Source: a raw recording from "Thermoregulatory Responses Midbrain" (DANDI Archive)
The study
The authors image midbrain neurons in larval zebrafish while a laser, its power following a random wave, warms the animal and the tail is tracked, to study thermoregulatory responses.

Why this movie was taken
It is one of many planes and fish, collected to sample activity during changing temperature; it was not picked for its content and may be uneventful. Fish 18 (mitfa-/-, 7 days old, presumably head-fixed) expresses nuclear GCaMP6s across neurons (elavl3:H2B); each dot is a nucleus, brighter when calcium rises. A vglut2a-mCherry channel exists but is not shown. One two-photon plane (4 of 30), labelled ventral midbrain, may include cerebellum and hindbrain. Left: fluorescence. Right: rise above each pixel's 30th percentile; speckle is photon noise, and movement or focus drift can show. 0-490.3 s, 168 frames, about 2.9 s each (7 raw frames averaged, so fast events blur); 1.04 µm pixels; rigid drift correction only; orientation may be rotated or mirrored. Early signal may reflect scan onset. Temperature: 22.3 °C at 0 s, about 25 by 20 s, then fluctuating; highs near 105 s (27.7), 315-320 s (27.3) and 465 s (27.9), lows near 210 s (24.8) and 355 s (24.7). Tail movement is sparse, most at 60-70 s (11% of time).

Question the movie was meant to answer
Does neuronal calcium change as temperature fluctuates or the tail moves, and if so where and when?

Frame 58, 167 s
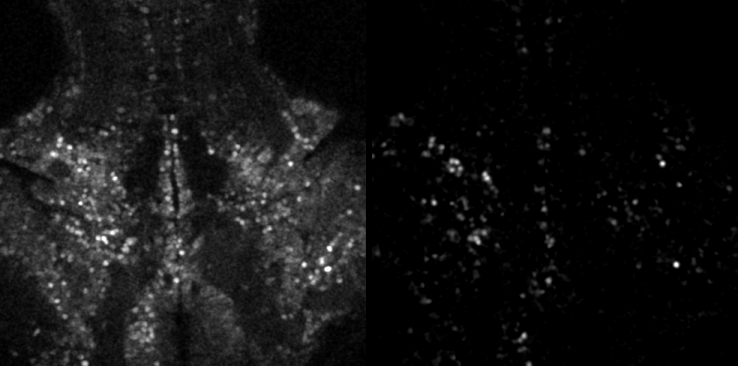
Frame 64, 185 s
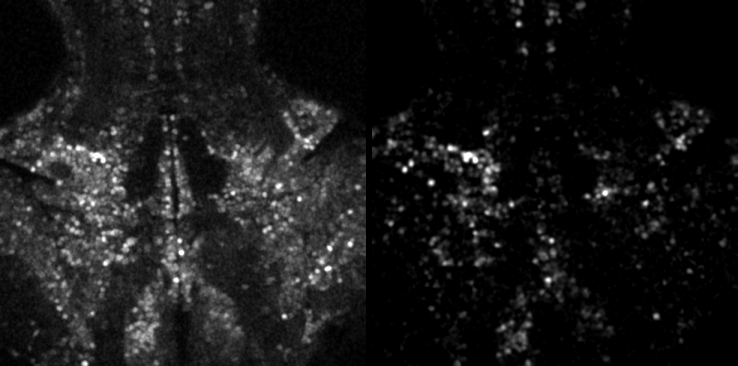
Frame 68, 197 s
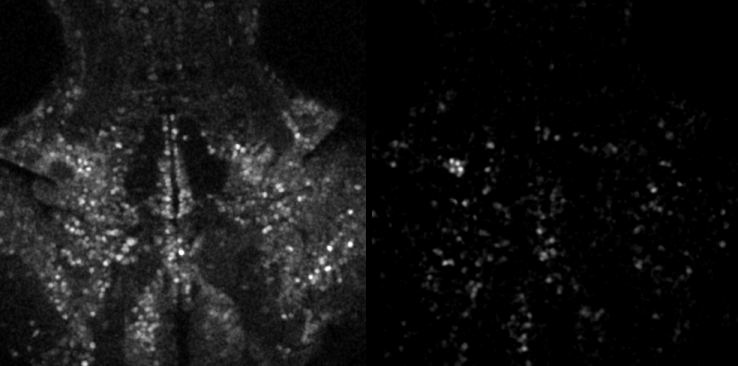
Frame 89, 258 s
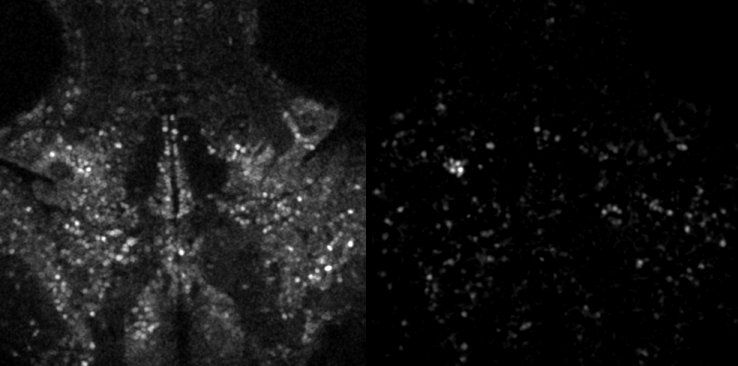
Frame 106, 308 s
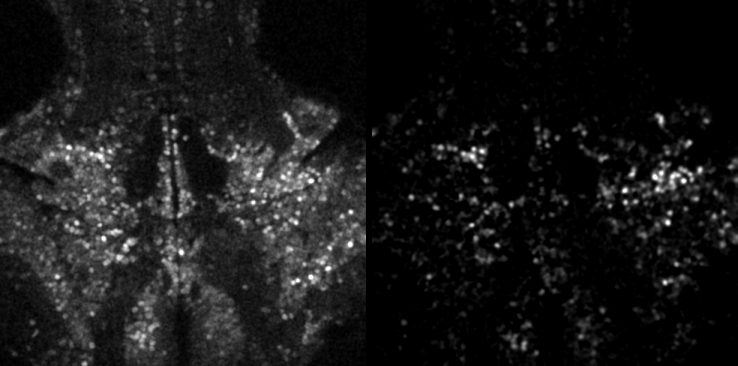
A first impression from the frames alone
A neuron active in most movement bursts appears to sit directly beside the rosette that falls silent in them. Seen: a single nucleus at the same place brightens at 153, 223, 238, 250, 294, 317-320, 379, 437 and 461 s, all in or next to bursts. The touching rosette is weak or silent in most of these frames and crisp in the intervals (for example 123, 197, 258, 279 and 390 s). Inference: immediate neighbours may carry opposite-sign swim signals, as in local inhibition or a swim-off/swim-on pair. A small repeatable displacement during movement could also swap the rosette for a nucleus at another depth. However, the rosette was also silent at 361-379 and 408-429 s with almost no tail movement, so swim inhibition cannot be its only control.

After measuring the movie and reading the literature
Four linked neurons switch on after swims
In one larval zebrafish, a tight group of four cells that rise and fall together became more active within 12 seconds after 13 of 14 bursts of movement-related activity, while a neighbouring cell was active during the bursts themselves.

Three tests the stronger readings need could not be run: the red channel for depth shifts, bout-resolved timing from raw frames, and any perturbation. Cause and mechanism are therefore untested, and everything below concerns four rosette cells and one neighbour in one fish.

The cells are real. Four nuclei form a rosette with nearly identical traces (r 0.85-0.96). A nucleus N, 8-11 µm away, is active in 15 of 19 movement bins and 3 of 25 still bins, and does not correlate with them. Independence at that distance rules out bleed-through.

The proposed opposite sign is mostly not there. Zero-lag correlation is about zero. The rosette was already silent before four of the bursts that show it dark, and is as dark in long still periods. When on, it fell in 5 of 5 bursts (p=0.014-0.02), but at two of them (173, 235 s) several static neighbours fell as much; three are clean. Only 5-6 of 18 rosette falls coincide with swim activity.

The stronger relation is later. The rosette rises within 12 s of 13 of 14 swim events, in all four nuclei, against 35% for shifted events and at most 71%; 461 s fails. Of 13 onsets, 11 coincide with or closely follow swim activity (38% expected). The result is the same with a proxy picked only from the tail record.

Temperature is a serious competitor. Lagged temperature explains more variance than swimming alone (0.32 against 0.22). Swim history still adds to it beyond every shift, but by only about 0.02 in R2.

Could processing make this? Averaging seven raw frames blurs order within 2.9 s and could hide or mix a dip and a rise in one frame, so dips are less secure; it cannot create rises over several frames. The rise-above-baseline display was not used for the traces, which come from the fluorescence panel. Rigid correction leaves shifts under 0.5 px; a depth change in burst frames is not excluded.

Adjacency is probably chance: 16-39% of ROIs in this lobe have a swim-on ROI within 12 px.

No rosette was found in five other movies, of different planes. Delayed single cells in fish 35 are suggestive only: 15 pass, but a shift gave 13, and 4 of 15 follow all five bursts.

The nearest paper opened, the dataset's own MINE study (PMC10310322), reports mixed temperature-swim neurons; the passages read describe no such ensemble. Post-swim calcium and swim-timed suppression are known in tectum and torus longitudinalis on a faster scale (PMC10667368). What is left as new is modest: one compact, synchronous group with a slow post-swim rise.

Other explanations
1) N locally inhibits the rosette, or the two are an opposite-sign pair (about 5%). The test needed (ablation, stimulation, transmitter label, bout-resolved timing) cannot be run here. For: falls in 5 of 5 on-state bursts, clear in 3. Against: zero-lag r about 0, rosette rises after the bursts, most falls occur without N, and adjacency is common.
2) Displacement or focus change (about 7%). The red channel needed to exclude depth shifts is not available. For: image correlation falls to about 0.80 in bursts; static-pixel correlation falls from 0.94 (rest-on) to 0.87-0.88 (event); 8 of 26 and 4 of 26 static ROIs drop as much as the rosette at 173 and 235 s. Against: shifts <0.5 px, 0-2 of 26 static ROIs match the drop at 185, 250 and 291 s, and rises last for many frames.
3) Temperature alone, with swims merely co-occurring (about 18%). For: lagged temperature R2 0.32 against swim 0.22; autoregressive gain similar to swim. Against: swim adds beyond temperature more than any of 133 shifts, though the gain is small.
4) Slow nuclear indicator making a swim-locked cell look late: unlikely, since N and other cells in the same field peak at zero lag.

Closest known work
Nearest: PMC10310322 (opened, relevant parts), same dandiset: neurons driven jointly by temperature and swim history. Left as new: one compact, synchronous four-cell group with a rise seconds after swims, in one fish.
PMC10667368 (opened, passages): tectal firing drops just after swim onset, and 214 of 352 torus longitudinalis neurons (61%) have post-swim calcium. Same: swim-timed suppression and post-swim activity. Differs: hundreds of milliseconds, other regions.
PMC6134141 (opened, passages): hindbrain swim-correlated cells, and cerebellar cells suppressed during a moving visual stimulus. Differs: stimulus-timed, no later rise.
Not opened (openings only): PMC6947483, motor inhibition of lateral-line hair cells (peripheral); PMC10166860, heading activity updated by swims and otherwise stable for seconds.

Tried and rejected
Opposite-sign coding (zero-lag r about 0). Lateral shift exchanging cells. Special adjacency (common in this lobe). A similar post-swim cluster in five other movies (none). A bilateral counterpart: the best far-side ROI (297,135), r=0.78, is not at the mirror position. General swim-off control of the rosette (5-6 of 18 falls only). Temperature-only account (weakened, not excluded).

